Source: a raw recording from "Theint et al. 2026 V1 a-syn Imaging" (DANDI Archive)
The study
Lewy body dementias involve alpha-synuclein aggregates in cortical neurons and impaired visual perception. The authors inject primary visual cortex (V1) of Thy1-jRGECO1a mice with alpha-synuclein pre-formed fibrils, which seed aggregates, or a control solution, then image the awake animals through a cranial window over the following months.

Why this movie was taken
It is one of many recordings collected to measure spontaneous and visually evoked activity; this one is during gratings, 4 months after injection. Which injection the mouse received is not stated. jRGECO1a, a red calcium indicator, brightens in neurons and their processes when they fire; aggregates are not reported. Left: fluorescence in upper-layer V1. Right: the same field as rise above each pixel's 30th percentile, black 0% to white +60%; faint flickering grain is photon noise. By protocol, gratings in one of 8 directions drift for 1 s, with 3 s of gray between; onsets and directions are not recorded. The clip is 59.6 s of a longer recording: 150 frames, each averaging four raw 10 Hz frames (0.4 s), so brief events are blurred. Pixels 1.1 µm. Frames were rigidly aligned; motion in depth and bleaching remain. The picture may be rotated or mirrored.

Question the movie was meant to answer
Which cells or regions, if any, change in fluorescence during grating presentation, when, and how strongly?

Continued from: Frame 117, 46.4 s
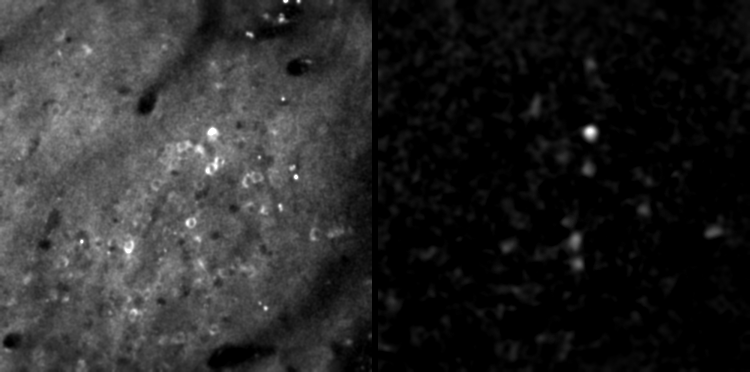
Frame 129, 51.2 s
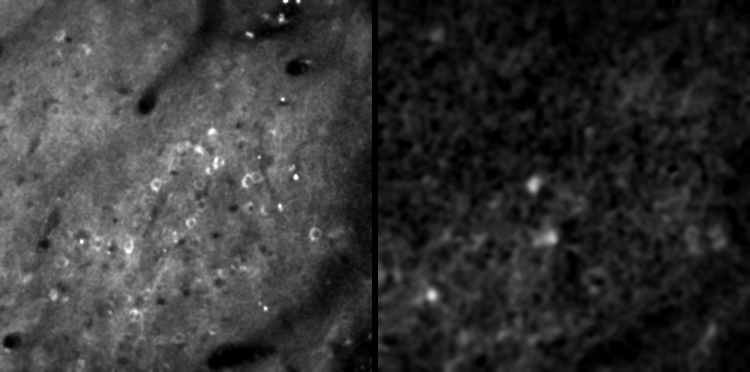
The upper-cluster pyramidal neuron pauses and fires again, before activity passes to three other neurons. It is nearly at baseline at 47.2 s, moderate at 48.0 s and weak at 48.8 s, then strong at 49.6 s. At 50.4 s it stays raised over dark neuropil, which favours spiking over refocusing, and by 51.2 s it is near baseline. The edge cell also peaks at 49.6 s, when thin strands, perhaps dendrites, reappear near it.

Between these episodes, the neuron with the dendrites at 3.2 s rises again at 47.2 s, over very dark neuropil. A close neighbour of the upper neuron bursts at 47.6 s, as the lower-vessel neuron rises, and a distant neuron on the opposite side bursts at 48.0 s; all are largely lost by 48.8 s. At 51.2 s, three scattered somata rise from near baseline; one ring sharpens markedly, so focus may add to its signal.

Neuropil drops at 47.2 s while the compact spots stay steady, which fits quieting better than motion. The upper neuron, the edge cell and the strands all return at 49.6 s, 4 s after 45.6 s, strengthening a grating response at that phase. Missing repeats would be expected of direction-tuned cells, but the upper neuron's 48.0 s activity shows that it also fires off the cycle.

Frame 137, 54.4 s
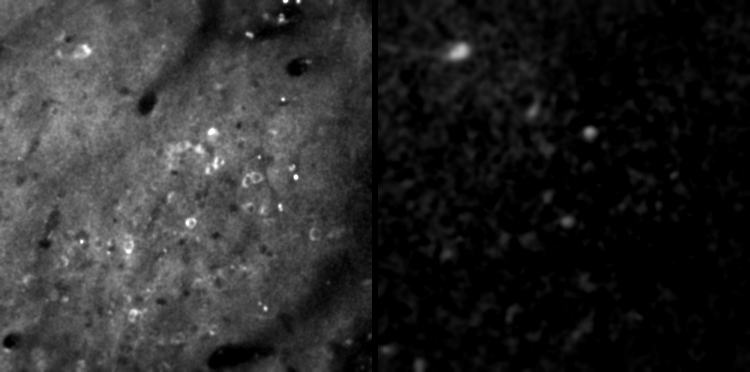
The upper-cluster pyramidal neuron fires another long burst, while other cells join only briefly. The three somata active at 51.2 s fall by half or more by 51.6 s as neuropil falls, so their brief firing ended. The upper neuron then appears at 52.4 s, climbs through 53.2 s, dips at 53.6 s and reaches the ceiling at 54.0 s. More than a second of signal over dark neuropil favours repeated spikes, probably in two bouts. By 54.4 s its signal has dropped by about half, consistent with spiking slowing or stopping.

At 53.2 s a cell to its side and one well below the cluster also brighten; both are lost by 54.0 s. At 53.6 s the pair member that fired at 45.6 and 49.6 s rises again, more weakly. At 54.4 s a neuron across the upper vessel jumps from a faint rise and becomes the strongest, probably a separate burst, although its rings sharpen too. Much of the opposite side falls below its usual level, as uneven quieting or slight tilt could produce.

The upper neuron's onset precedes the 53.6 s expected from its 45.6 and 49.6 s rises, weakening that reading for this cell, while the pair member keeps to the 4 s spacing.

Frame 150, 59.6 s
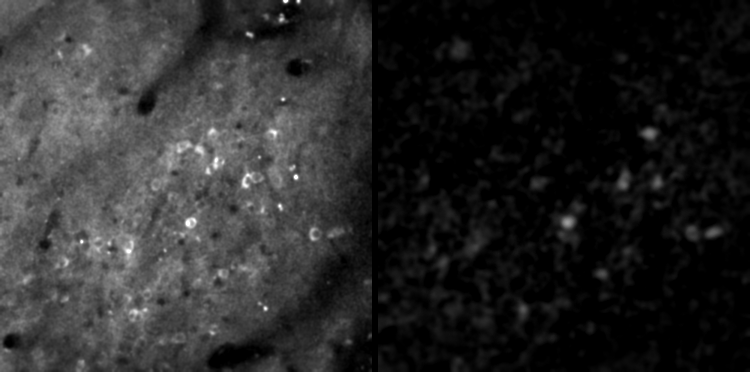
The network ends the clip with small sets of pyramidal neurons firing in turn on a rhythm that only the whole minute reveals. The neuron across the upper vessel has largely faded by 55.2 s. The cell below the centre then approaches +60% and declines over the next two frames, an ordinary decay after a burst. Neuropil is broadly raised in these frames while the central neuron stays dim.

At 56.8 s neuropil is dark, yet the edge-side neuron of 8.0 and 20.0 s and the neuron that dominated at 1.6 s are raised, favouring spiking. At 57.6 s the edge cell of 45.6 s, the pair member and the thin strands return together, with a cell over the lower vessel. The upper-cluster neuron rises moderately from 57.6 to 58.8 s and is lost by 59.6 s, as the central neuron strengthens with scattered cells.

That 57.6 s group repeats one seen at 37.6, 45.6 and 49.6 s, at one point in a 4 s cycle. Over the minute, neuropil averaged about 5% more during half of each cycle than during the rest, in all 15 cycles. Activity locked to the 4 s presentation is therefore clear, though without onsets it cannot be assigned to grating or gray, and small cycle-locked movement may contribute.

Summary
Pyramidal neurons in upper-layer V1 take in calcium when they spike, and jRGECO1a turns this into brightening that fades once firing stops. Over the minute, activity passed among small, changing sets of cells while most labelled neighbours stayed near baseline. Groups rose near 1.2, 12.4, 20.4, 24.8, 38.0 and 45.6–46.0 s, with staggered onsets and endings. At 3.2 s one upper-cluster neuron burst strongly enough to fill its dendrites with calcium. Other episodes were dominated by one or two cells: a neuron beside the lower vessel exceeded +60% at 12.4 s and fell by about half per frame after 12.8 s. Another upper-cluster neuron was active repeatedly, including 17.6–20.4 (with pauses), 29.6–30.4, 39.6–42.4, 45.6–46.4 and 52.4–54.4 s, probably through sustained spiking. The central neuron had its own episodes, near 10–12, 30 and 36.8–39 s, and was rising again at 59.6 s.

Neuropil rose and fell across the field, often by about 10% within one frame. Compact bright spots that do not report calcium did not follow it, so depth motion is not its main cause; pooled calcium in dendrites and axons is likelier.

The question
The movie answers this in good part. Fluorescence follows the 4 s presentation cycle. Neuropil averaged about 5% more from 0.4 to 2.0 s of each 4 s than from 2.4 to 3.6 s, in all 15 cycles, and more than half of the 63 most active somata kept to the cycle. In a recording of the same mouse without gratings, neuropil had no such rhythm and only about 1 soma in 20 did, as chance predicts. In other work, V1 neuropil responds to gratings more reliably than single somata (PMC5519560).

Individual cells preferred different parts of the cycle. The neuron that dominated at 1.6 s rose in seven successive cycles up to 25.2 s, usually in the first 1.2 s. The edge cell, one of a neighbouring pair and thin strands beside them came later, for example at 37.6, 45.6, 49.6 and 57.6 s, on selected cycles, as tuned cells would. Others, including the lower-vessel neuron, showed no lock. Peaks reached the +60% ceiling, so true sizes are unknown.

Without onset times, grating, offset and gray-period activity cannot be told apart, and small movement locked to the cycle may add to the rhythm. Nothing here identifies the injection or its effect.

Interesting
1. Cells fired in at least two groups, about a second apart within the cycle. The later one could be the grating response and the earlier one anticipation or arousal, or they could be onset and offset responses. In most other grating recordings of this dataset, neuropil peaks within about 0.8 s of each multiple of 4 s from the recording's start; the same rule here would put grating onset near the later group. I am confident of the rhythm, not of this assignment. Stimulus times, with running and pupil records, would settle it.

2. The upper-cluster neuron stayed active for seconds at a time, even over dark neuropil (40.8, 50.4 s), and close neighbours often fired independently: at 12.4 s one cell below the centre faded as the next brightened. This could reflect strong drive or excitability and the mixed tuning known in rodent V1. I am fairly confident in the events, not their cause; direction tuning and pairwise correlations after neuropil correction, compared across both injection groups, would test it.

3. Compact bright spots held steady while nearby somata burst and neuropil changed. They could be lysosomal indicator, known in this mouse line (PMC6181368), or autofluorescent material. I am confident they are stable, but unsure of their identity. Imaging unlabelled tissue, then staining the same field for LAMP1 and phosphorylated alpha-synuclein, would distinguish these from aggregates.

